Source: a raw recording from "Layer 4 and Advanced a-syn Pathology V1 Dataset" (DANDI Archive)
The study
Alpha-synuclein preformed fibrils, which seed Lewy-like aggregates, were injected into mouse primary visual cortex (V1). Neuronal calcium was then imaged in living mice, in layer 4 at 3-6 months after injection and in another mouse line at a later stage.

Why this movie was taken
It is one of many runs, here spontaneous activity 5 months after injection; no stimulus is described. The file does not say whether this Scnn1a-Cre:GCaMP8s mouse got fibrils or was a control. Two-photon imaging of GCaMP8s, targeted mainly to layer 4 excitatory neurons; it brightens when they fire and does not label aggregates. Left: fluorescence, fixed contrast. Right: same field, rise above each pixel's 30th percentile in this clip (dF/F), black 0% to white +92%; falls below baseline are not shown, fine speckle is noise and embossed edges are tissue motion. Excerpt of raw frames 2302-2901 of 3000, recorded at 10 Hz; 4 averaged per frame, so 0.4 s per frame, 0-59.6 s on the clip's clock; brief events are blurred. Rigidly aligned (largest shift 1 px), downsized and smoothed; bleaching not corrected. Scale not recorded; orientation may be rotated or mirrored.

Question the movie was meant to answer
Which neurons in this field change their calcium signal during a spontaneous run, when, and how are these changes distributed in space and time?

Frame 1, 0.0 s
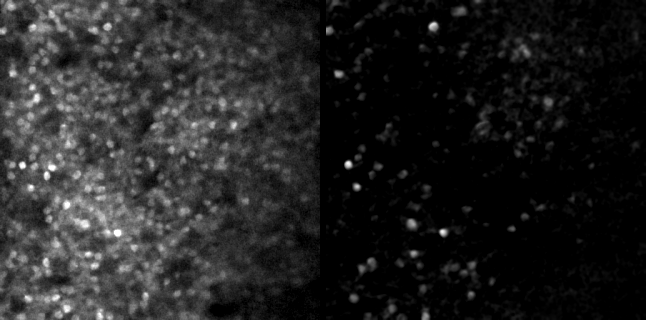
These are excitatory neurons of mouse V1, mainly in layer 4, the main target of visual thalamic input. They excite one another and pass activity on to layer 2/3. When a neuron spikes, voltage-gated channels let calcium in and GCaMP8s brightens; as the calcium is cleared, the signal falls over a fraction of a second or longer, so each 0.4 s frame reports recent firing rather than single spikes. With no stimulus described, activity here probably reflects ongoing thalamic and recurrent drive, shaped by arousal and movement. The wider study asks whether seeded alpha-synuclein pathology alters such activity, but this animal's treatment is unknown and aggregates are unlabelled.

The network starts in a sparse state. Hundreds of somata carry resting fluorescence, yet only a handful stand strongly above their own baseline, scattered among many weakly raised or silent neighbours. In the close-up, two active cells lie fairly near each other and others are farther apart, with quiet tissue between, so one frame gives no evidence of a field-wide burst. A fainter, diffuse rise elsewhere could be neuropil or out-of-focus cells. Some bright somata show little dF/F, so they may simply express more sensor or fire steadily. Dark gaps are probably blood vessels; the dim side may reflect weaker expression or poorer optical access.

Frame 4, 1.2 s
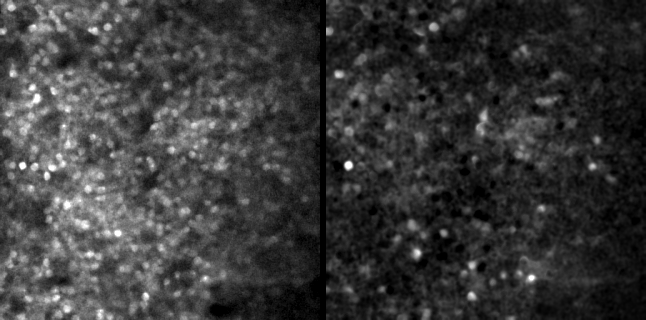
The network's shared background activity rises while strong somatic firing stays sparse. Diffuse dF/F spreads through the neuropil, the mesh of dendrites and axons between somata; it rises by 0.4 s, partly subsides at 0.8 s and is broader at 1.2 s. Many cell-sized dark spots remain inside this haze, probably somata at or below baseline while the processes around them carry calcium. That argues against a uniform brightness artefact, although slight axial tissue movement could contribute. The fluctuation probably reflects summed synaptic and axonal activity, perhaps linked to arousal or movement, which is not measured here.

Individual neurons follow their own time courses. One neuron in the lower field brightens from 0.8 s and is among the strongest by 1.2 s, and another climbs gradually. Meanwhile, two initially active cells dim, as expected when calcium is cleared after firing slows. One cell near the field's edge stays bright throughout, suggesting sustained or repeated firing.

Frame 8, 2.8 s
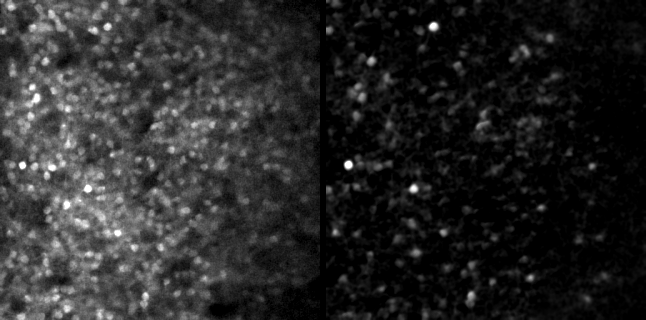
The set of active neurons turns over while overall firing stays sparse. In the close-up, one neuron is near baseline at 2.0 s, clearly raised at 2.4 s and among the brightest by 2.8 s, so it probably fired a short burst across two or more frames. A neuron near the top of the field, already raised, jumps at 2.4 s and stays high, suggesting renewed firing. Two cells in the lower field fade over the same seconds, consistent with slowed firing and calcium clearance. The edge cell remains bright throughout. These cells are scattered and rise or fall at different times, which argues against one shared burst driving them.

The diffuse signal dips at 1.6 s, is back by 2.0 s and nearly vanishes at 2.8 s while strong somata persist. Embossed edges at 1.6 s show sideways tissue motion, but that movement is over by 2.0-2.4 s, when the haze is broad and soma-sized dark spots stand inside it. Neuropil calcium therefore remains a good explanation, and in other V1 recordings neuropil signals are coherent over at least 200 micrometres (PMC5519560). The abrupt, field-wide loss at 2.8 s could also include an axial shift.

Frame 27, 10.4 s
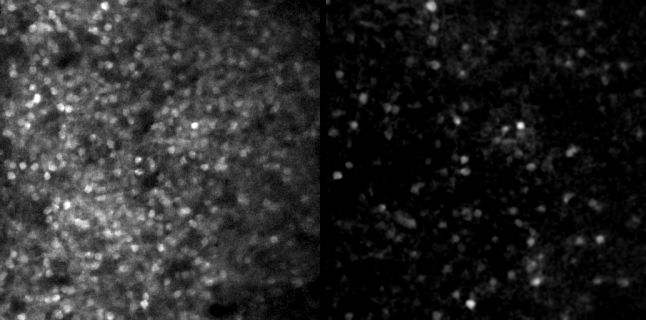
A loose group of neurons is recruited together, then activity returns to a sparse, changing set. An upper-left neuron becomes one of the brightest at 3.2-3.6 s. By 4.0 s several cells in the lower field brighten, and more join there and elsewhere until strongly raised cells peak at 4.8 s, roughly five times as many as at 3.2 s; fewer than half remain by 6.0 s. Shared local input or recurrent excitation may link them, but most of the population stays quiet, so this is partial co-activation rather than a field-wide burst. An elongated signal beside the lower group may be a process or local neuropil. Embossed edges at 4.4-4.8 s show tissue motion, so the faintest rises at the peak are less certain.

Single neurons differ in persistence. The neuron that switched on at 2.4-2.8 s sinks gradually and is nearly gone by 5.2 s; GCaMP8s halves in about 200 ms in mouse brain once calcium falls (PMC10060165), so its spiking probably tapered. One mid-field neuron switches on by 4.8 s and remains prominent through 10.4 s, probably through repeated spiking, because one brief burst should decay sooner. The long-active edge cell finally declines, and other cells rise at 8.0 and 9.2 s, so turnover continues.

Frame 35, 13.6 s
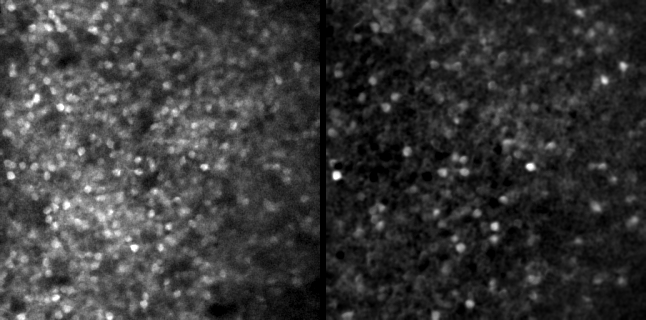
The network recruits a new partial set of neurons, in steps rather than as one volley. The mid-field neuron that stayed prominent until 10.4 s falls to about half its rise by 11.6 s, too slowly for clearance alone, since GCaMP8s halves in about 200 ms in mouse brain (PMC10060165); its spiking probably tapers. In the close-up, two other neurons are prominent at 11.6 s, and one of these has largely faded by 12.4 s, probably after a brief burst. Two adjacent neurons rise at 12.0 s and stay raised through 13.6 s, so they probably keep firing. By 12.8-13.2 s a small central cluster joins them, while a nearby cell already active at 11.6 s brightens further. Far from these, a neuron at one edge becomes very bright by 13.6 s. Close neighbours may share input or excite one another, but many somata stay dark.

The haze collapses at 10.8 s without measurable sideways movement, active somata dim too, and it returns by 11.6 s. A lull in neuropil activity or a small axial shift could each do this. Its uneven spread at 13.2 s fits real neuropil activity.

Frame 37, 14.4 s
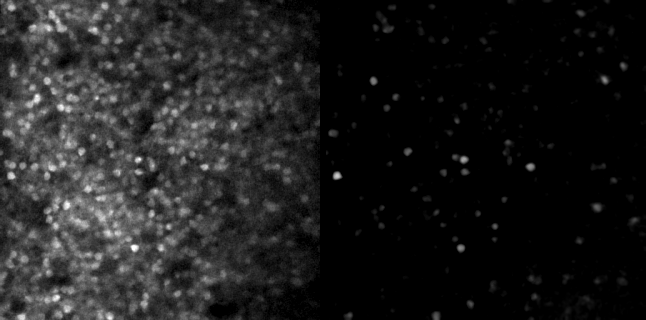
Firing in the group recruited since 11.6 s wanes unevenly, while the background signal shared by the whole field is lost. The haze thins at 14.0 s and is almost gone at 14.4 s, when diffuse fluorescence is about a quarter lower than at 13.6 s. Somata lose only about a tenth of their contrast with their surroundings, and sideways movement is slight, so a loss of calcium signal in the surrounding processes fits better than a uniform loss of brightness. GCaMP8s is fast enough, halving in about 200 ms in mouse brain (PMC10060165). An axial shift cannot be excluded, so dimming shared by all cells is weak evidence that each stopped firing.

Differences between neurons are more telling. In the central cluster, one cell brightens at 14.0 s and outshines its three neighbours at 14.4 s, so it probably fired again while they did not. A neuron toward the upper edge also gains against the falling background. By contrast, a strong cell below the cluster has lost much of its signal by 14.0 s, more than its neighbours, consistent with calcium clearance after a burst. The brightest edge neuron remains strongly raised, so activity is still sparse and cell-specific.

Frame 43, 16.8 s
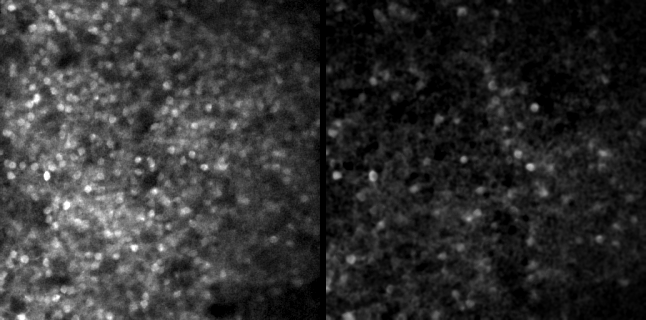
Neurons continue to enter and leave the active set one by one, and diffuse activity then spreads around them. In the close-up, one neuron switches on by 14.8 s and stays raised through 16.8 s, probably through repeated spiking. Another rises at 15.2 s, peaks at 15.6 s and then declines only gradually, keeping much of its rise at 16.8 s; clearance after one short burst should be quicker, so its spiking probably tapers. The central-cluster cell that outshone its neighbours holds until about 16.4 s and then weakens against a rising background, so its firing has probably slowed. By 16.8 s a neuron on the left of the close-up has brightened sharply, and another has joined a long-active cell beside it.

The haze flickers at 15.2 s, vanishes at 15.6 s and is broadest at 16.8 s, when the tissue is well in register. That later rise is patchy, with dark soma-sized gaps and a brighter band that contains several active somata, so neuropil calcium is its likeliest source. Some movement accompanies the first pulse, and axial shifts cannot be excluded.

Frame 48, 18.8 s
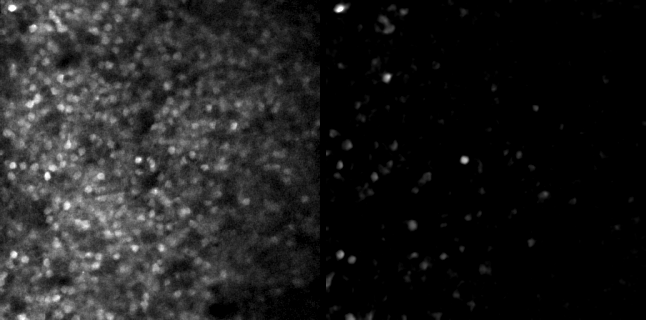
The network hands its activity to a new scattered set of neurons, and the shared background disappears. In the close-up, the central neuron is only weakly raised until 18.0 s, then jumps at 18.4 s and stays bright at 18.8 s, so it probably fired a burst on top of weaker firing. A corner neuron brightens from 18.0 s and another toward the same side switches on at 18.4 s. Because these cells hold strong signals while the field dims, their rises are unlikely to be a shared brightness artefact. A neuron below and left of the central one turns on more gently at 17.6 s and remains visible.

The two neighbours prominent at 16.8-17.2 s fade unevenly by 18.0 s, before the haze collapses, which fits slowed firing and calcium clearance.

The haze retreats to one side at 18.4 s, where several somata are active, and is lost by 18.8 s. Retreat toward the active cells suits local neuropil calcium, although some tissue movement at 18.4-18.8 s means an axial contribution remains possible.

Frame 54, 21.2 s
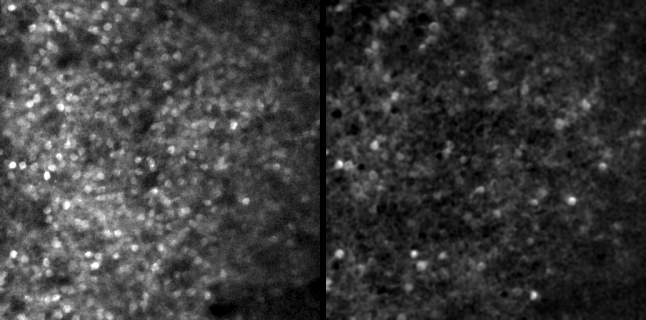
Activity passes from the cells prominent at 18.8 s to a new scattered set, and the old cells switch off at different speeds. In the close-up, the upper-left neuron holds through 19.2 s but is largely gone by 20.0 s, as expected when firing stops and calcium is cleared. The central neuron instead weakens gradually until 21.2 s, probably because its spiking tapers off; GCaMP8s usually falls faster after one brief burst. Both decline while the background rises at 19.6-20.0 s, so shared dimming cannot explain their fading.

A small group to the right and a single neuron nearer the center are active from 19.6 to 20.4 s, then weaken. By 21.2 s two neurons on the left stand out sharply, as do several lower cells and one farther right that was already raised at 20.4 s. These peaks exceed the broad haze, suggesting real firing. The haze itself nearly vanishes at 20.8 s and returns at 21.2 s with almost no sideways movement and much less change in soma contrast than in the diffuse signal, so neuropil calcium is the better explanation here, though an axial shift is not ruled out.

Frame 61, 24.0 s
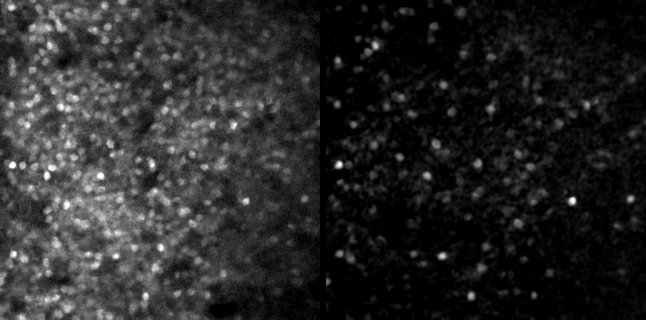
The network recruits its broadest set of neurons in several seconds, yet they fire in a staggered order. At 22.0 s a local patch of diffuse signal in the close-up sits around several somata that stand out clearly by 22.4 s, so neuropil calcium from local input is more plausible here than in the field-wide flickers. A short row of neurons on the far side peaks together at 22.4 s and weakens by 23.2 s, perhaps through shared input.

By 23.2 s dozens of scattered somata are raised, although the haze is weaker than at 21.6 s, which argues against a simple brightness increase. A small focal shift could still add some of the fainter, simultaneous rises. One lower close-up neuron is strongest at 23.2-23.6 s, while another above it peaks at 23.6 s.

At 24.0 s most cells dim with the background, so slowed firing cannot be separated from shared dimming. Two neurons in the lower close-up strengthen anyway, suggesting renewed firing, and the long-active left cell stays bright.

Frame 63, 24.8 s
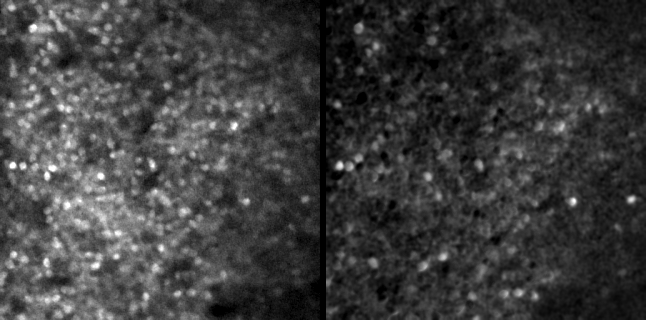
The broad set recruited by 23.2 s disbands, leaving a few persistent neurons and some new local recruits. Most moderately raised cells dim further at 24.4 s. In the close-up, the upper-left neuron and one right of center do not recover at 24.8 s, even though the background rises. This fits slowed firing and calcium clearance, though a focal shift could also hide them. The right-edge neuron stays strong throughout, and one near the top center holds up while its surroundings dim at 24.4 s, so both probably kept firing.

At 24.8 s a neuron beside the long-active lower cell brightens, as does a short row near the bottom of the field. Toward the upper left, another neuron climbs from 24.4 s. Neighbours rising together may share input. The haze returns within one frame, with soma-sized dark spots and embossed edges; axial motion probably explains much of it, so the fainter rises are uncertain.

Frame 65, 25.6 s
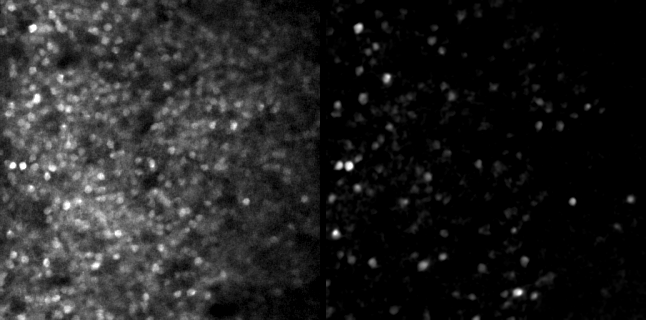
A few neurons begin or renew firing while the signal shared by the field disappears. Toward the upper left, one neuron is inconspicuous through 25.2 s and among the brightest at 25.6 s. A left-edge neuron is already raised at 25.2 s and climbs further, and of two adjacent cells above it, the one farther from the edge strengthens until it outshines its neighbor. In the close-up, a lower-right neuron emerges at 25.2 s and holds through 25.6 s. These cells gain or hold against a falling background, so recent spiking explains them better than a shared brightness change.

The row near the bottom now diverges: its middle cell brightens while its neighbors weaken. Shared input may have started their rise, but it did not keep them in step.

Embossed texture at 25.2 s marks sideways tissue motion, which alone would not dim the whole field. The near-total loss of haze by 25.6 s could be quieter neuropil, an axial shift or both. The right-edge close-up neuron dims with this loss, so slower firing is uncertain.

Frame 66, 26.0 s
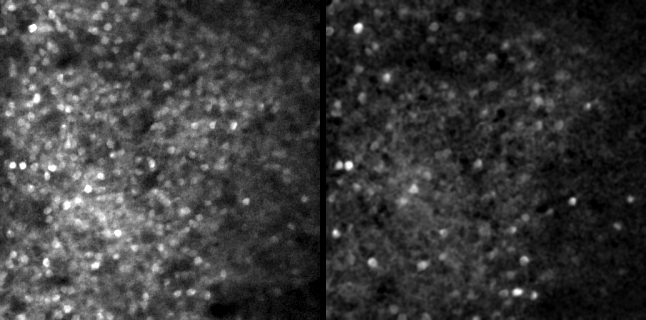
One neuron in the upper-left part of the close-up fires while most of the active set persists or winds down. Nothing marks it at 25.6 s, yet at 26.0 s it is the strongest cell in that area and also brighter in raw fluorescence, so it probably fired a burst within the last 0.4 s. A neighbor below it was already raised, and a soft glow surrounds the pair, which could be local neuropil input or out-of-focus processes. A central cell lower down also strengthens modestly.

Other cells fade against the rising background, so shared dimming cannot explain it. The upper-left neuron that appeared at 25.6 s is already weaker, as are the left-edge cell and one at the far right, consistent with slowed firing and calcium clearance. The middle cell of the bottom row stays bright, probably still spiking.

The haze returns across the field within one frame, leaving soma-sized dark spots. The tissue is now well in register and the glow is strongest around the newly active pair, so neuropil calcium is the likelier source, with an axial shift still possible.

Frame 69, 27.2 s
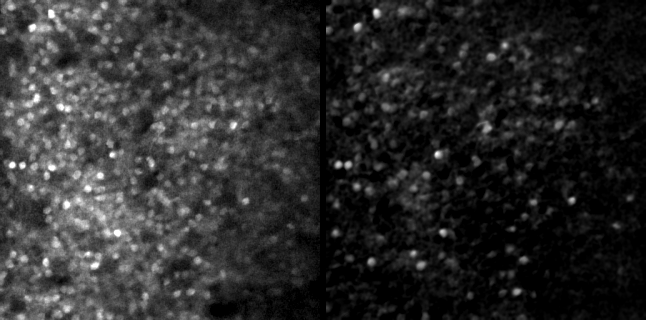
The network swaps a few members of its active set while the shared background drops. In the close-up, the neuron that fired at 26.0 s weakens steadily through 27.2 s and its lower neighbor is barely visible by 26.8 s, consistent with a brief burst followed by calcium clearance. The glow around them outlasts the haze, which thins across the field at 26.4 s, and several nearby somata remain modestly raised. That makes local neuropil or out-of-focus activity more likely there than motion alone.

Other neurons start firing against this darker background. One near the top of the close-up is faint at 26.4 s, then jumps at 26.8 s and holds; another near the top edge of the field does the same beside a long-active cell that is now dimming. Both also brighten in raw fluorescence. A lower-central neuron strengthens from 26.4 s and stays raised, probably with continued spiking. The bottom row keeps fading, its middle cell lasting longest.

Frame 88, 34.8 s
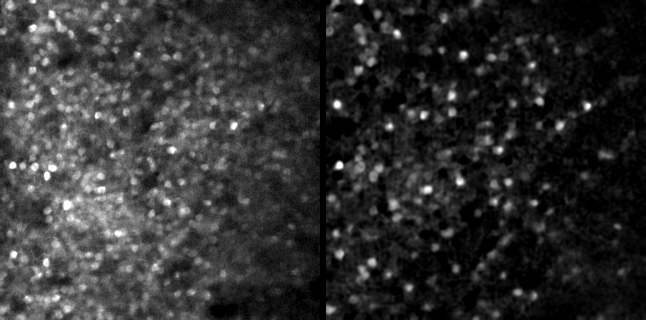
The network passes through a mostly quiet spell, broken by one brief surge, and then recruits one of its broadest sets of active neurons so far. Most somata sit near baseline at 28.8 and 31.2 s, but at 30.0 s about 50 are strongly raised, more than twice as many as in the frame before or after. Haze rises with them while the tissue hardly moves sideways, so a short burst of shared input is plausible; an axial shift could add to it. In the close-up, an upper-left neuron peaks near 30.4 s and still stands out most at 31.2 s, so it probably kept firing; it fades by 33.6 s. The local haze around it at 29.6 s, with a short bright streak below, could be neuropil or a dendrite.

Recruitment starts with modest rises by 32.4 s. The haze at 33.6 s has soma-sized dark spots, and by 34.8 s it has thinned while many somata stay bright or brighten, which supports real firing. Timing still differs: a lower-left neuron bright at 33.6 s is nearly lost by 34.8 s, as calcium clears. Of two neighbours further right, one weakens while the other strengthens. The long-active left-edge pair also separates, only its outer cell staying strong.

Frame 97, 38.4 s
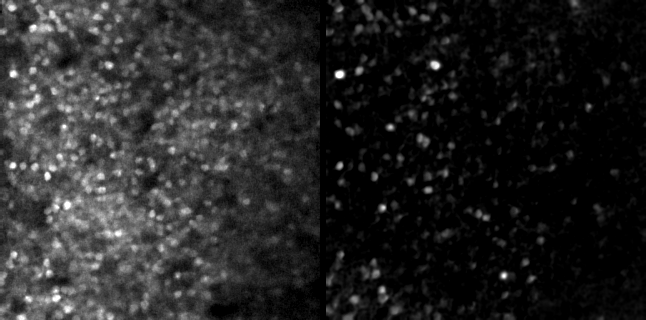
The broad set stays recruited for more than two seconds, then disbands cell by cell, and a few neurons fire as it empties. Its membership shifts meanwhile: about 50 or more cells are strongly raised at most moments through 37.2 s, then about 35 at 37.6 s and 15 at 38.4 s. Sustained shared or recurrent drive would explain this better than one volley. In the close-up, an upper-left neuron climbs by 36.0 s, stays bright through 37.2 s and then fades, while a lower-left one peaks near 36.0 s and declines, as expected when calcium clears after firing slows. The strongest lower neuron holds until 36.8 s before weakening.

The mid-left neuron instead brightens again at 37.2 s, and a lower-field cell outside the close-up switches on by 37.2 s and remains visible. Two neurons near the top of the close-up, modestly raised at 37.6 s, are the brightest by 38.4 s and also brighten in raw fluorescence, so they probably fired bursts.

Embossed, crescent-shaped edges from 36.8 s indicate tissue motion, so the faint fragments are unreliable as firing and the final field-wide darkening may exaggerate the silence.

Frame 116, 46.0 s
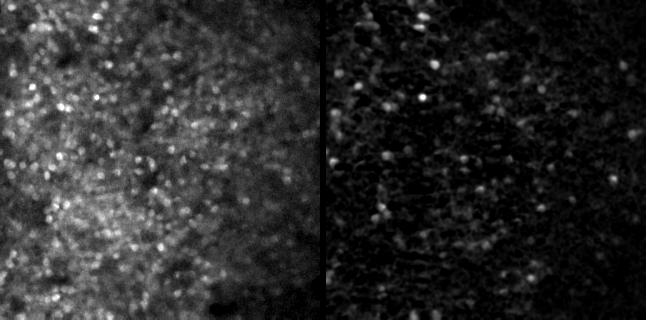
The network stays sparse, and a few neurons now hold their calcium signal for many seconds. Of the two close-up neurons that stood out at 38.4 s, both are strong at 39.6 s. The left one then weakens to a low level by 43.6 s, whereas the right one stays bright through 44.8 s and dims only modestly by 46.0 s. Such persistence probably needs repeated spiking, though unusually slow calcium clearance in that cell is possible.

A neuron just below it climbs from 39.6 s to become the close-up's brightest by 46.0 s, probably through increasing firing. Others join briefly: a lower-left corner neuron peaks near 42.4 s and is lost by 44.8 s, while a left-edge cell peaks at 44.8 s and fades.

The low activity at 39.6-40.8 s makes the lull at 38.4 s look less like a momentary artefact. Haze comes and goes afterwards, and at 46.0 s horizontal streaks indicate tissue motion, so new rises toward the top and far right are tentative.

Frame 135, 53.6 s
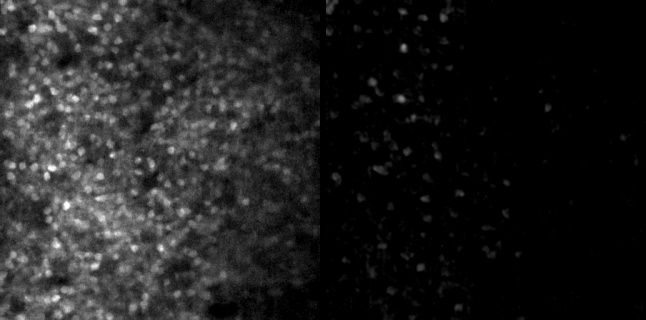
Activity is handed from the long-lasting upper-left pair to a few newly firing neighbours, and then the field falls to its quietest state so far. In the close-up, the lower cell of the pair is strongest at 46.4-47.2 s and declines unevenly until it is almost lost at 53.6 s, probably as its spiking tapers off. The upper cell weakens by 49.6 s, brightens again at 51.2 s and then fades, suggesting renewed firing.

A central neuron builds to a peak at 49.6 s but is barely distinguishable at 51.2 s despite the rising haze, so its firing probably stopped and calcium cleared. By 51.2 s a cell beside the pair and a corner neuron have switched on; the corner cell strengthens at 52.4 s as the background falls, which supports real spiking. The tentative rises near the top at 46.0 s persist through 49.6 s, making firing more likely there.

The broad haze at 51.2 s lasts one frame and comes with little sideways movement, so a brief neuropil surge is plausible. From 52.4 to 53.6 s the lull is sustained, and only a couple of somata are strongly raised at its end. Fluorescence falls everywhere, by about 8% on one side and grading to 18% on the other, so quieter neuropil or a slow focal tilt could be involved; silence on the dim side is uncertain.

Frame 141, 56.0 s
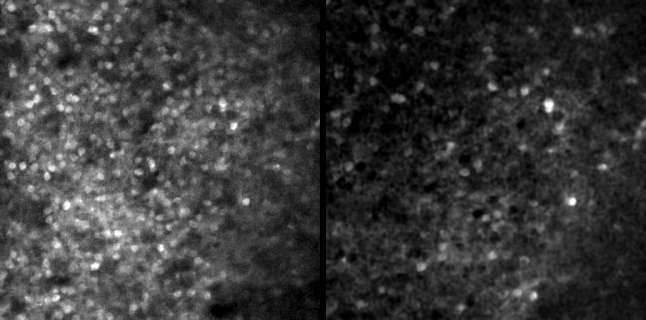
A tight local group of neurons fires almost together and then falls silent within about two seconds. In the close-up, about five neighbouring cells emerge from a faint shared glow at 54.0 s, stand out by 54.4 s and remain strong at 54.8 s. The far side is still dark at 54.0-54.4 s, so local shared input or recurrent excitation, with some neuropil calcium, explains this better than field-wide motion. The group weakens by 55.6 s without a matching loss of haze, consistent with brief bursts followed by calcium clearance.

The right-hand close-up neuron instead keeps climbing from 54.0 to 56.0 s, probably through continued spiking. Outside the close-up, an upper-left neuron jumps at 54.4 s and fades by 55.6 s, while one on the opposite side builds from 55.2 s and surges at 56.0 s, also brightening in raw fluorescence.

The dim side's signal recovers over several frames, reaching its usual level by 54.8 s. So gradual a return fits neuropil activity resuming as well as a slow tilt or focal shift. The broad haze at 56.0 s, with soma-sized dark spots and little sideways movement, more likely includes neuropil calcium.

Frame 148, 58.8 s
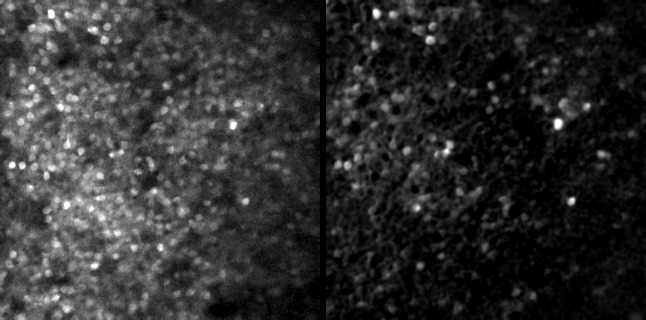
Firing passes between neighbouring neurons while a few cells stay active throughout. The right-side neuron that surged at 56.0 s fades by 57.6 s, as calcium clears after a burst. Just below it, a neighbour emerges at 56.4 s, strengthens by 57.6 s and stays bright through 58.8 s, also in raw fluorescence. One may help drive the other, but a single sequence cannot show a connection. The right-hand close-up neuron remains strong, probably still spiking.

In the close-up, the lower-left neuron peaks at 56.8 s and then declines, while the left-edge cell peaks around 57.6-58.0 s before weakening. A small upper-left group is raised from 57.6 s and persists. Toward the field's upper left, two adjacent neurons have switched on by 57.6 s, and another pair nearby is prominent by 58.8 s, so local co-activation recurs at staggered times.

At 58.8 s the tissue shifts sideways by different amounts across the field, which explains the embossed texture. Diffuse fluorescence falls only slightly and mostly on the far side, so the movement may hide weak signals; the lower field's silence is therefore uncertain.

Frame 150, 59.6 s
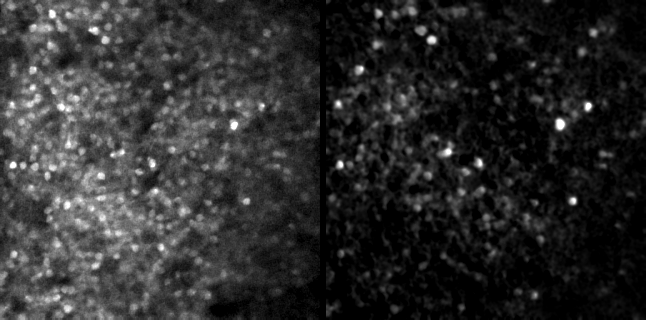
The network ends the clip with most cells quiet and activity changing cell by cell, but more neurons are active than at the start: about 30 stand strongly above baseline, against about 10 at 0 s. In the close-up, the upper-left neuron switches on by 59.2 s and stays bright, while a right-side neuron is nearly indistinct until it jumps at 59.6 s. It also brightens in raw fluorescence, which fits a burst, though it borders a dark gap, probably a vessel, where tissue movement could add to the rise.

Neighbours separate again. The left-edge pair is about evenly raised through 59.2 s, then the outer cell brightens as the inner one fades; in the central cluster, the lower cell stays strong while the upper one weakens. These opposite changes argue against a shared brightness shift and suggest different spiking despite any common input. The lower cell prominent at 58.8 s fades, as calcium clears.

Outside the close-up, the strong right-side neuron persists and its upper neighbour climbs steadily, probably still spiking. The lower field remains dark, so its silence stays uncertain.

